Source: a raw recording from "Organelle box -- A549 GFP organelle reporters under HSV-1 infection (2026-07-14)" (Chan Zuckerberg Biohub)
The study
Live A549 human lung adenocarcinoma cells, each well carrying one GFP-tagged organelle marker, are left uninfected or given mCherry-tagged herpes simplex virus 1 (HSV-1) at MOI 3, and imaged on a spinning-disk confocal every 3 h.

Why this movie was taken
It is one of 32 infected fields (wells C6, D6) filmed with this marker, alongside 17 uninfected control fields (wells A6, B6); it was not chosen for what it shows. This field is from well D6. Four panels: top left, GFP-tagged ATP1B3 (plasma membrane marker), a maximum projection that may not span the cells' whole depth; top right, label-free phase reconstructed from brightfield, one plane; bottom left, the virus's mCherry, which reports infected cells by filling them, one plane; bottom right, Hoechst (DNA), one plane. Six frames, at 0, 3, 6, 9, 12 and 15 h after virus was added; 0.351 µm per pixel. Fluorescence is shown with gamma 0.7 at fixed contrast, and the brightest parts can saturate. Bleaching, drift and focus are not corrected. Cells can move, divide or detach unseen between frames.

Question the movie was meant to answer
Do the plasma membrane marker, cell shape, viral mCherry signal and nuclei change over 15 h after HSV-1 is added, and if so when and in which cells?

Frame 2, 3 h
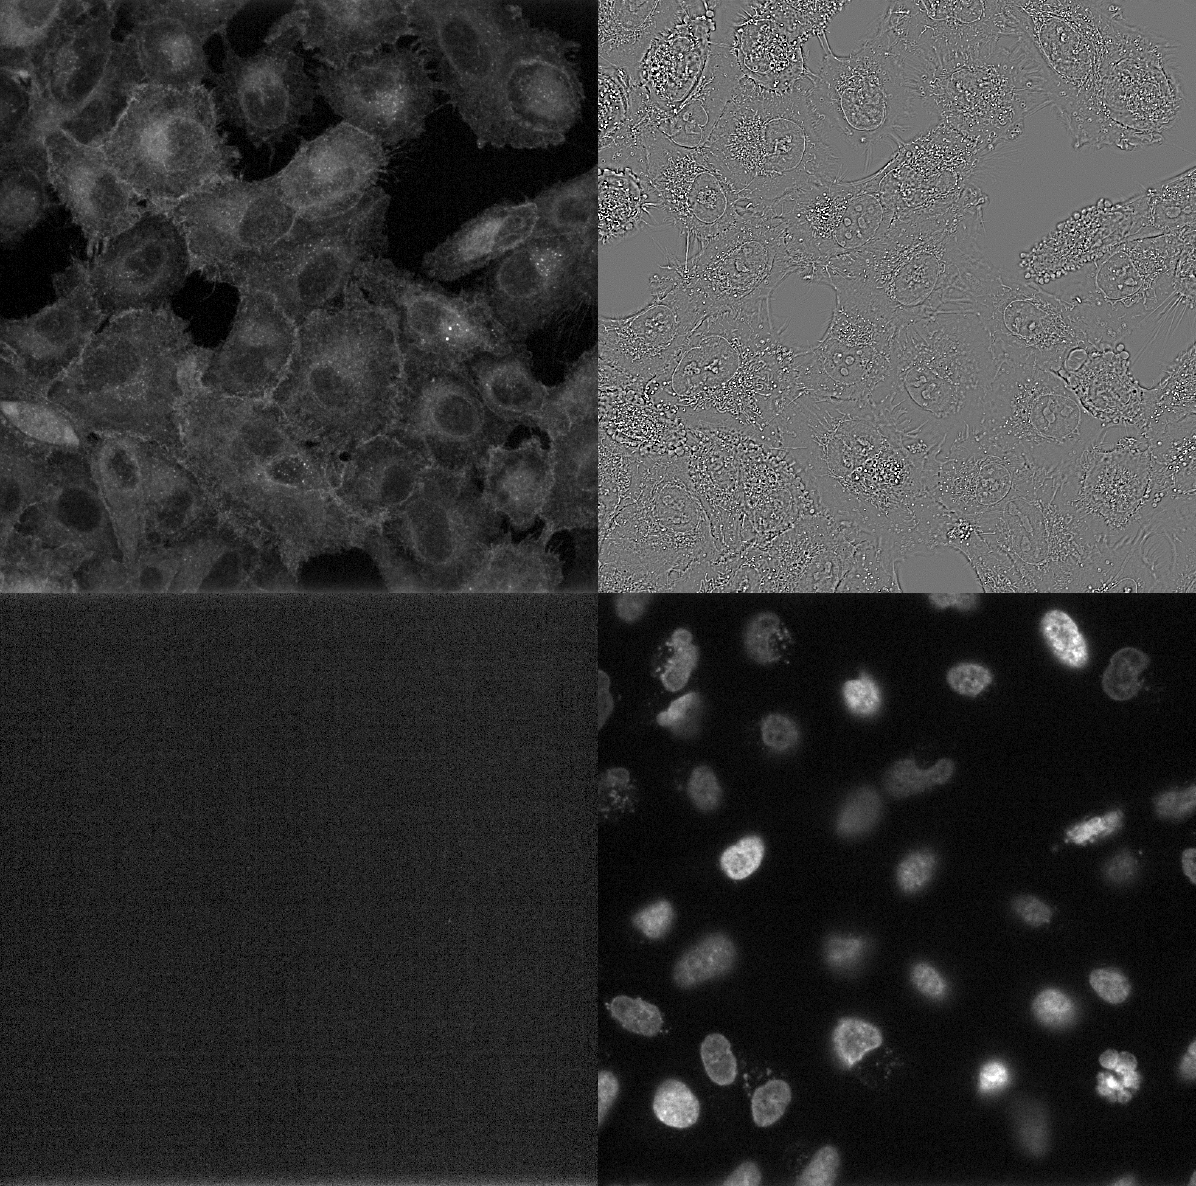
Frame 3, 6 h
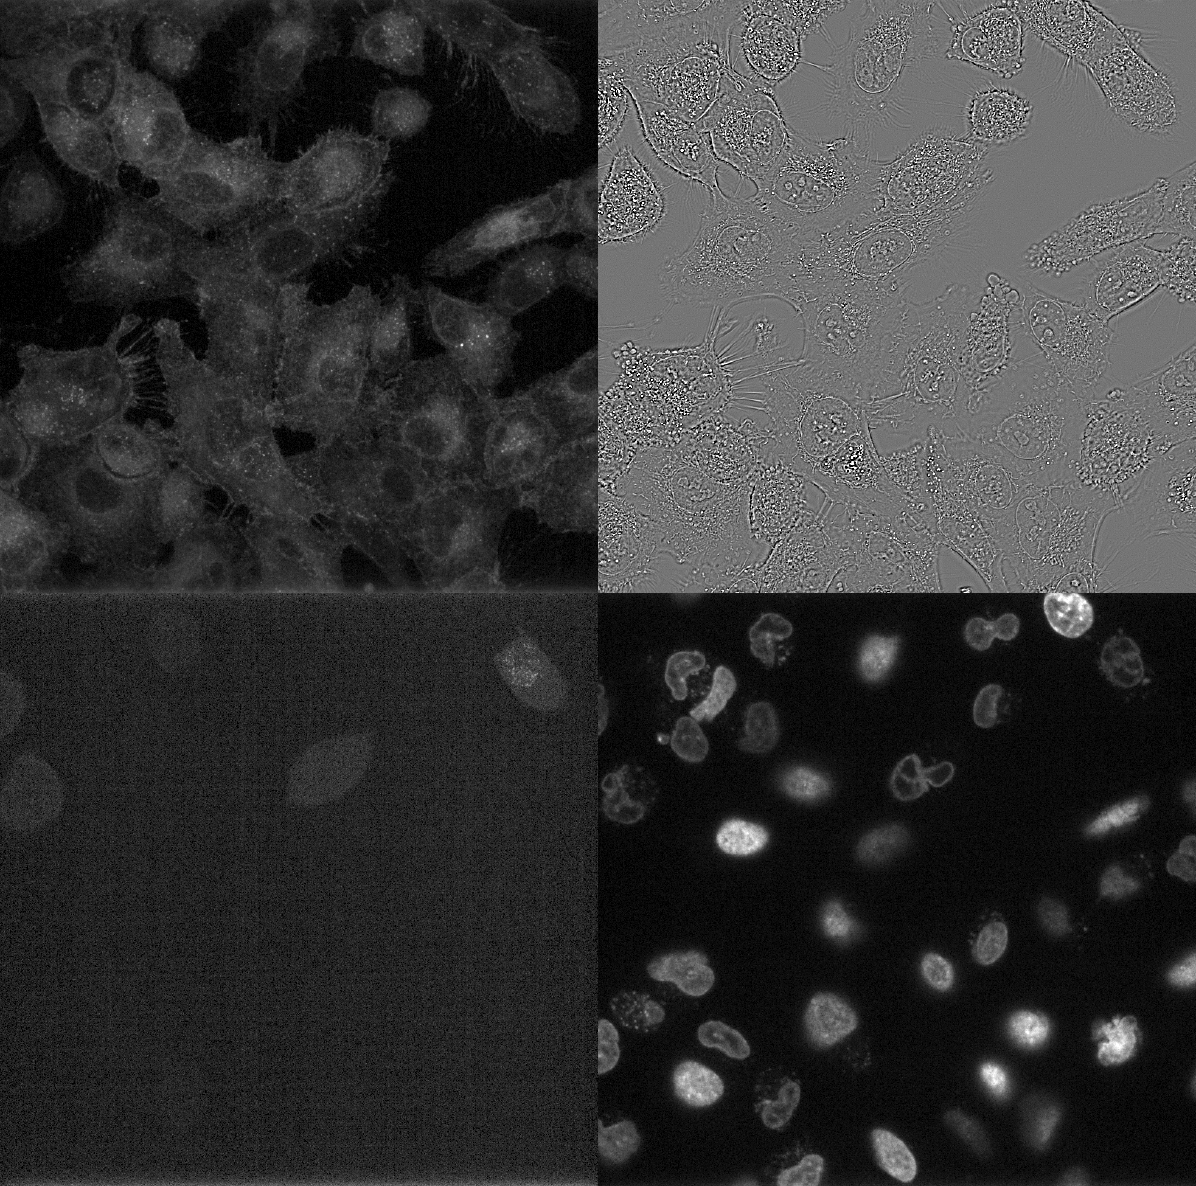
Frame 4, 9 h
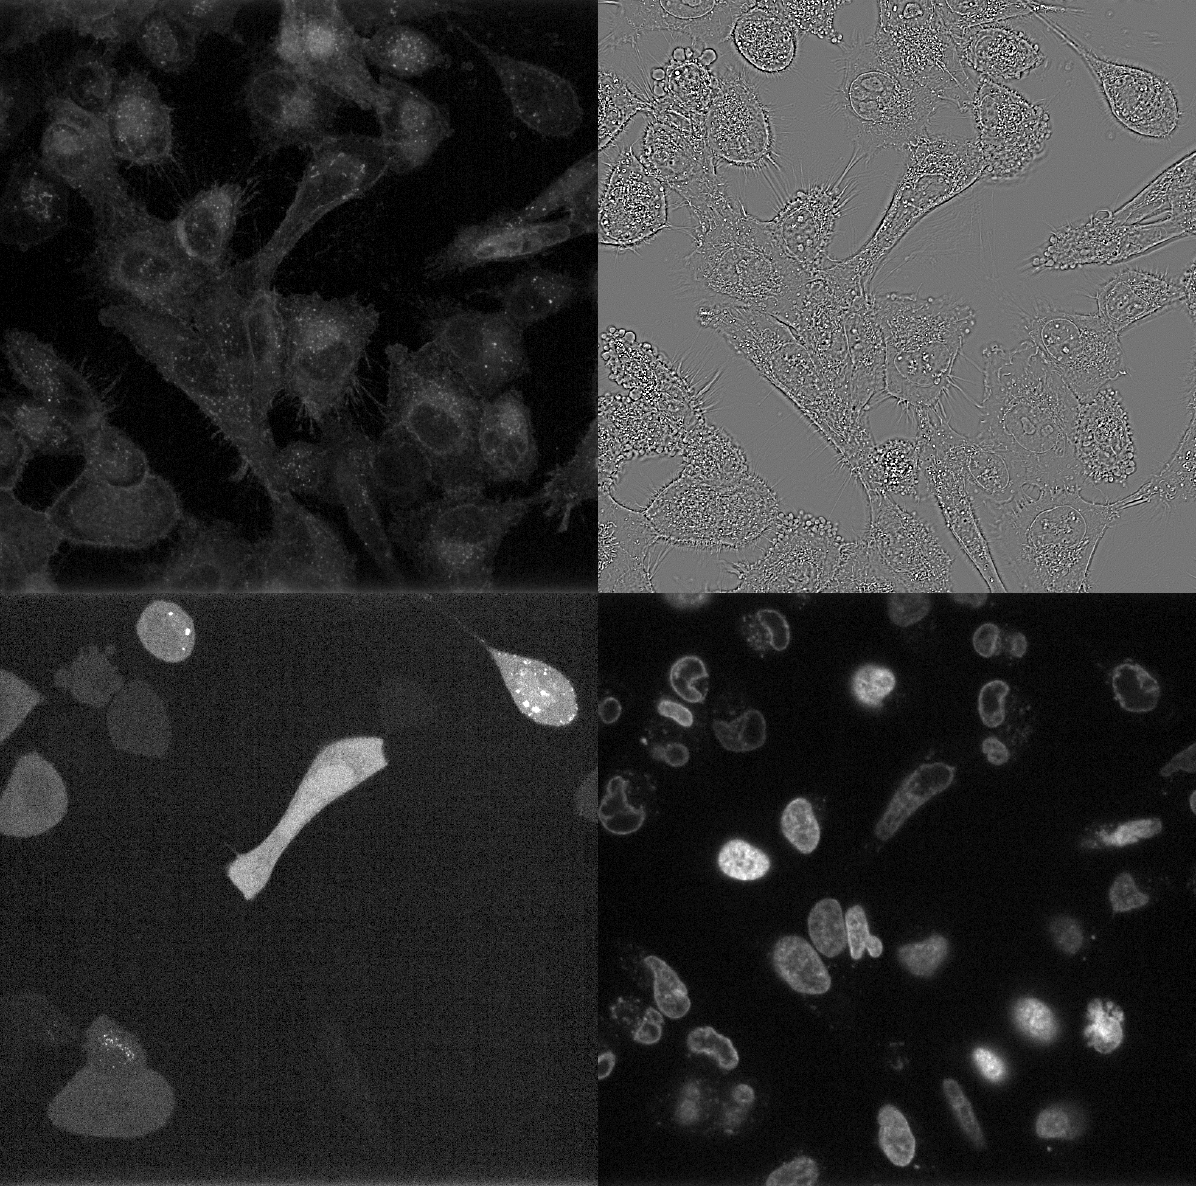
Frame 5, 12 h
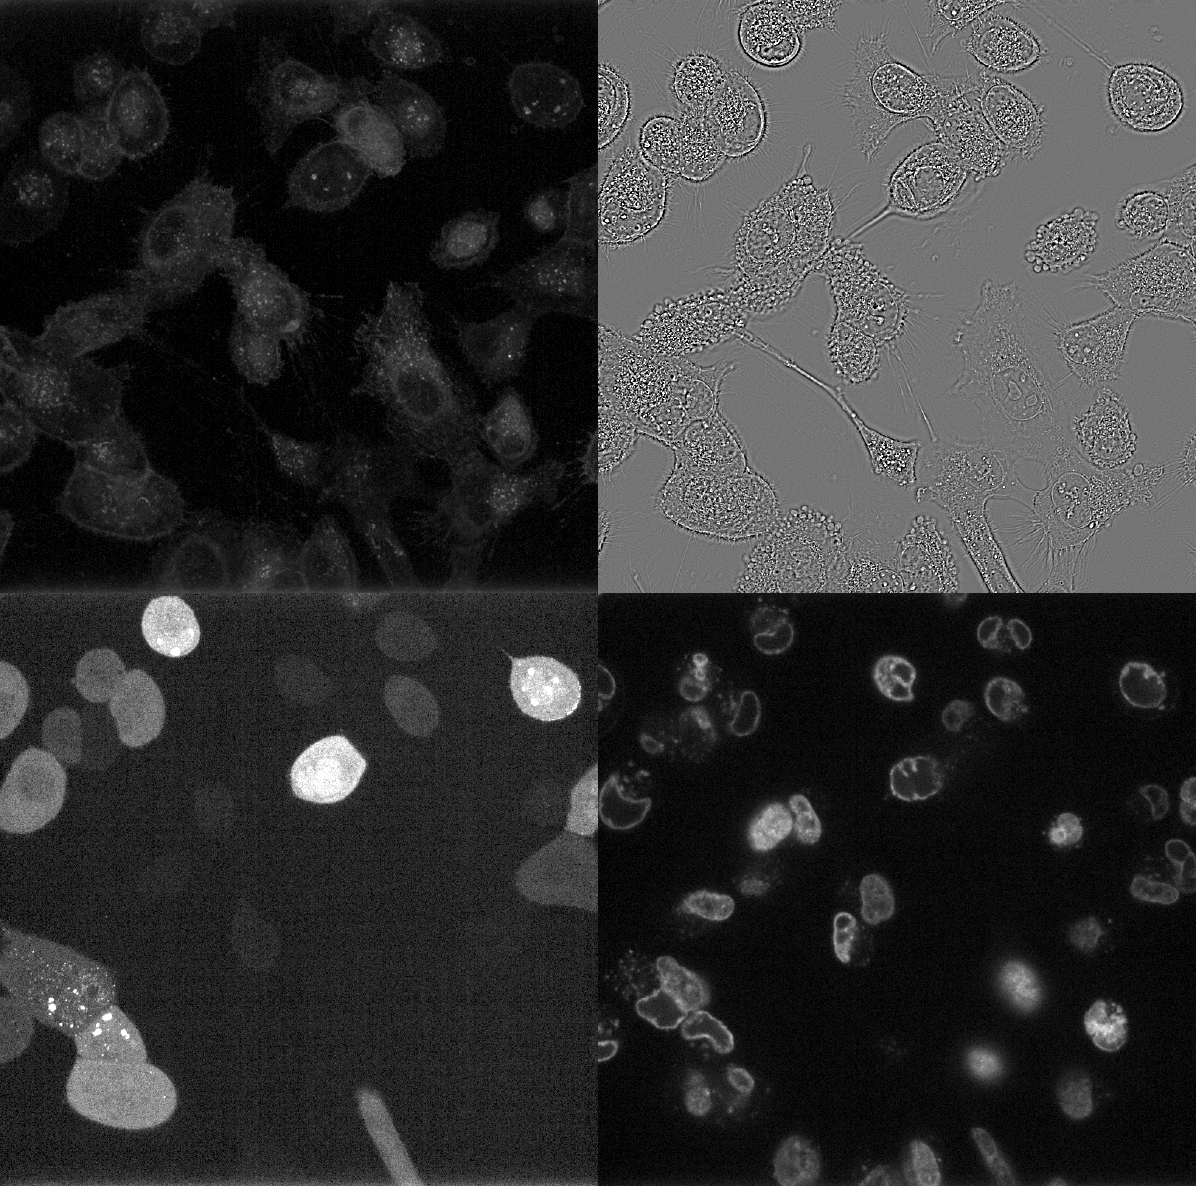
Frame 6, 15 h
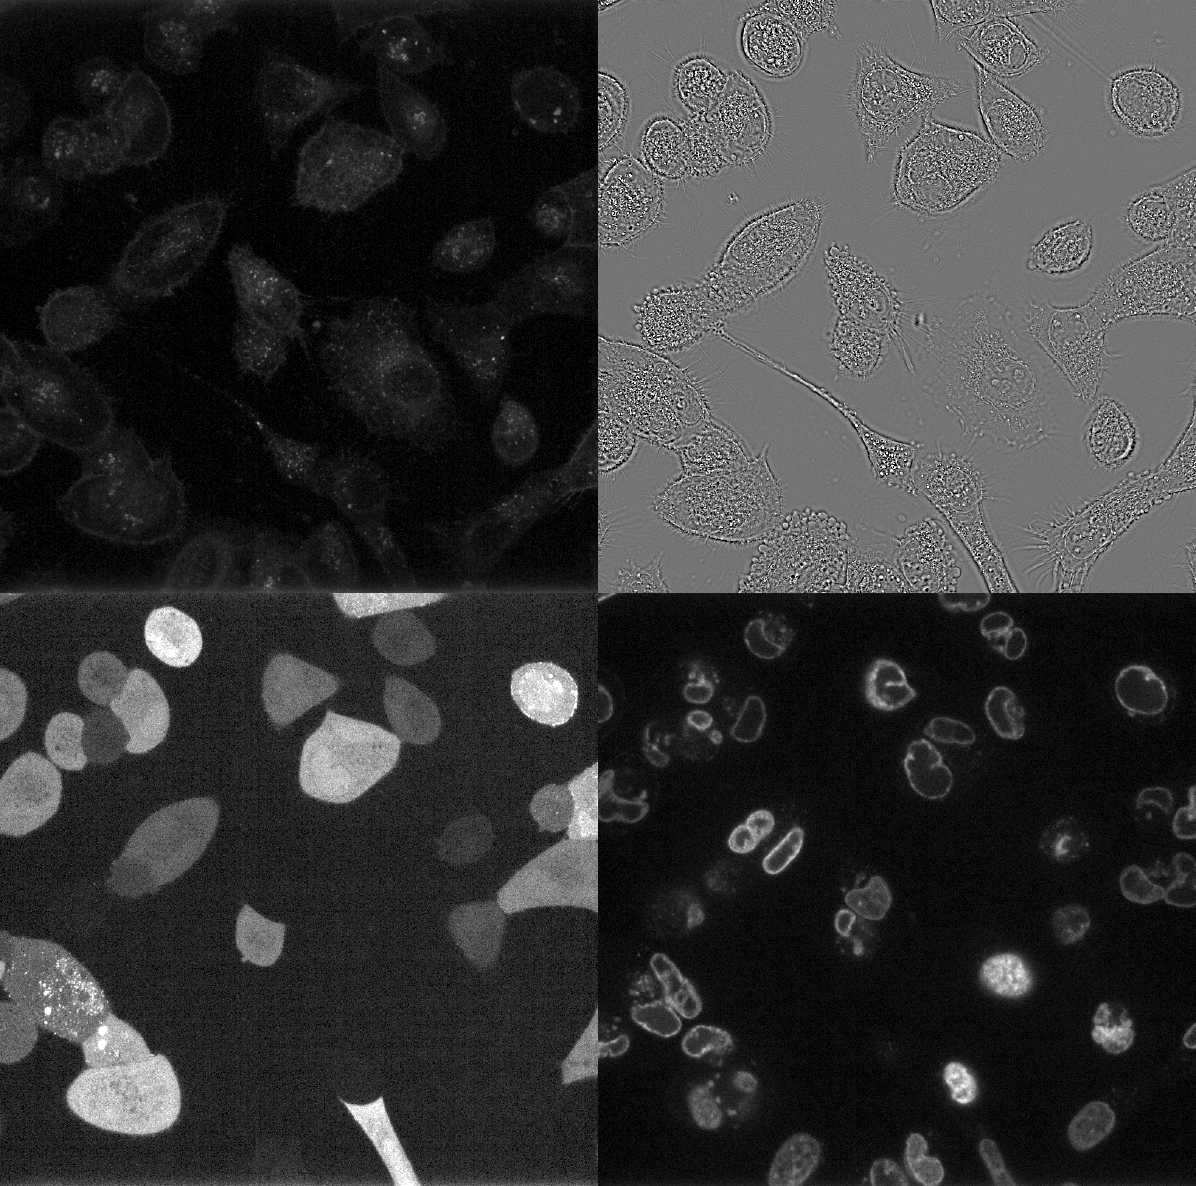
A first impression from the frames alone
A rounded infected cell appears to fuse with a reporter-negative neighbour, reversing its collapse. Frames: between 12 and 15 h the round, very bright cell and its neighbour are replaced by one broad body. This body is filled with mCherry, has mottled ATP1B3 without an internal border, and overlies two rimmed nuclei. By the notes' measurements its footprint grows (about 490 to 810 µm²) and mean mCherry falls by about a third with the total roughly kept, which is what dilution into a partner's cytoplasm predicts. Knowledge: HSV-1 glycoproteins can drive cell fusion, but many strains form few syncytia. Inference: fusion occurred late, after rounding, and the partner's membrane was comparatively rich in ATP1B3. Engulfment of one cell by the other (cell-in-cell) or re-spreading over the neighbour are alternatives.

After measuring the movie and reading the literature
Herpes-infected cell likely fuses with a neighbour
In one pair of touching human lung cells, a rounded cell full of herpes-virus reporter and a neighbour with almost none became a single two-nucleus body sharing the red protein between 12 and 15 hours, most likely because they fused, and one less certain case was seen in a second well.

The decisive tests (membrane z-stack, frames minutes apart, two-dye mixing, gB block) cannot be run on these data. The claim therefore concerns one pair of cells, with one less certain case elsewhere, and fusion is inferred.

At 12 h a rounded cell full of viral mCherry (at least 735 units over 494 µm²) touches an almost reporter-negative, ATP1B3-bright cell (31 units, 418 µm²). At 15 h one 822 µm² body with two rimmed nuclei stands there, filled with mCherry. The neighbour's nucleus went from 28 to 517 units while the donor's fell from 787 to 551. The observation is real.

The first reader's dilution argument does not discriminate: at 9 h, before rounding, the donor alone had the same area, mean and total (845 µm², 483, 3.31e6). ATP1B3 does not balance either. What favours fusion is the partner. Its gain is the largest of 259 dim-nucleus intervals in four infected fields, and the donor is one of only 2 of 24 bright nuclei that dimmed. Of 23 dim-beside-bright pairings it equalised most (0.94; one other 0.83, 21 at 0.55 or less). The largest interior mCherry step is 1.10-1.24, as inside single bodies, against 9.7 across this contact at 12 h. An engulfed or overlain intact cell should look dark in the single mCherry plane. Against this, the donor's own solitary onset was nearly as fast (+472), and one real contact elsewhere showed a step of just 1.29, so independent late expression by the neighbour is not excluded. The GFP projection could hide a border, and is given little weight.

The other dimming nucleus, followed afterwards, led to a case in another well (C6_7): a crescent cell dims as two adjoining dark territories rise from 26-44 to 284-367, while a nested round cell stays distinct at 143. A GFP line and an interior step of 1.75 remain, so it is less certain. None was identified in D6_0 or C6_14. Uninfected wells cannot test mixing, and paired nuclei are common there.

I put fusion of the main pair at about 82%. Viral glycoproteins as the cause are untested. 'Reversing its collapse' is not supported: the merged area is less than the two cells together (912).

No paper accompanies the data and the strain is not named. The nearest work opened, PMC5962101, calls fusion rare in HSV-1 infection and shows syncytia in fixed, salubrinal-treated Vero cells. What is left as new is a live before-and-after record in A549, with the caution that a few late reporter onsets may be transfers.

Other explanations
1. Neighbour independently became reporter-positive, still pressed against the donor: about 9%. For: asynchronous infection; donor gained +472 in 3 h alone; a hidden border is possible. Against: needs the largest gain of 259, a simultaneous donor fall and near-equal levels.
2. Donor re-spread over or under the neighbour: about 6%. For: area, mean and total match its 9 h state. Against: the second nucleus is filled with mCherry in the Hoechst plane.
3. Engulfment (cell-in-cell): about 2%. Against: an intact engulfed cell should be a dark hole in mCherry; none is seen.
4. Neighbour left and the donor nucleus split: about 1%. Against: nuclei accounted for.
5. Processing. mCherry and Hoechst are single planes, so projection cannot create their overlap, though axial blur can add signal from above or below. GFP is a maximum projection and can hide a border, so its missing border is given little weight. Gamma was inverted; saturation at 12 h only understates the donor's fall. Sharpness was similar (Hoechst Laplacian variance 9.2 to 11.0). Excerpting: the 3 h gap hides the event itself.
6. Pre-existing binucleate cells: closely paired nuclei are common in controls, but these two were separate at 12 h.

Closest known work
- Nearest: PMC5962101 (opened, passages). Says cell fusion rarely occurs in HSV-1 infections; gB, gK, UL20 or UL24 changes, or salubrinal with wild-type virus, give syncytia. Same: HSV-1-infected cells fusing by 12-18 hpi. Differs: fixed Vero cells scored by ZO-1 and DAPI. Left as new: only a live, before-and-after record of one probable (plus one less certain) reporter transfer in A549.
- PMC10675736 (opened, passages): HB94 forms clear syncytia, HN19 only a small portion of membrane fusion; fixed Vero cells. Same: low-level fusion. Differs: population readout.
- PMC12499918 (opened, passages): evolved syncytial variants in Vero cells; little entry-associated syncytia formation at high MOI. Differs: mutants.
- PMC8472851 (opened, passages): review stating virus-induced fusion spreads HSV-1 into uninfected cells.
- PMC7948757 (opened, passages): live HSV-1 staging reporter; retrieved passages report no cell-cell fusion.
- PMC10535440, PMC10892784 (abstract only): syncytial UL24 mutant; hyperfusogenic gB.

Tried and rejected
- Dilution with area growth as proof of fusion: non-diagnostic, since the donor had the same area, mean and total at 9 h.
- Binucleate counts, infected against control: not used; paired nuclei are common in controls.
- Main movie near (150,240): two separated nuclei at 9 h, together at 12 h, one uniform red spindle at 15 h. Undecided, both reporter-negative before.
- D6_0 pair with ratio 0.83: appears already one two-nucleus body.
- C6_14 dim nucleus at (109,38): in the image a separate dim cell remains beside the bright one; its apparent gain may be overlap.
- ATP1B3 balance: exceeds the donor's 12 h total (1.84e5) but is not conserved, and 4.4e5 was the donor's own 9 h total. Not used as support.

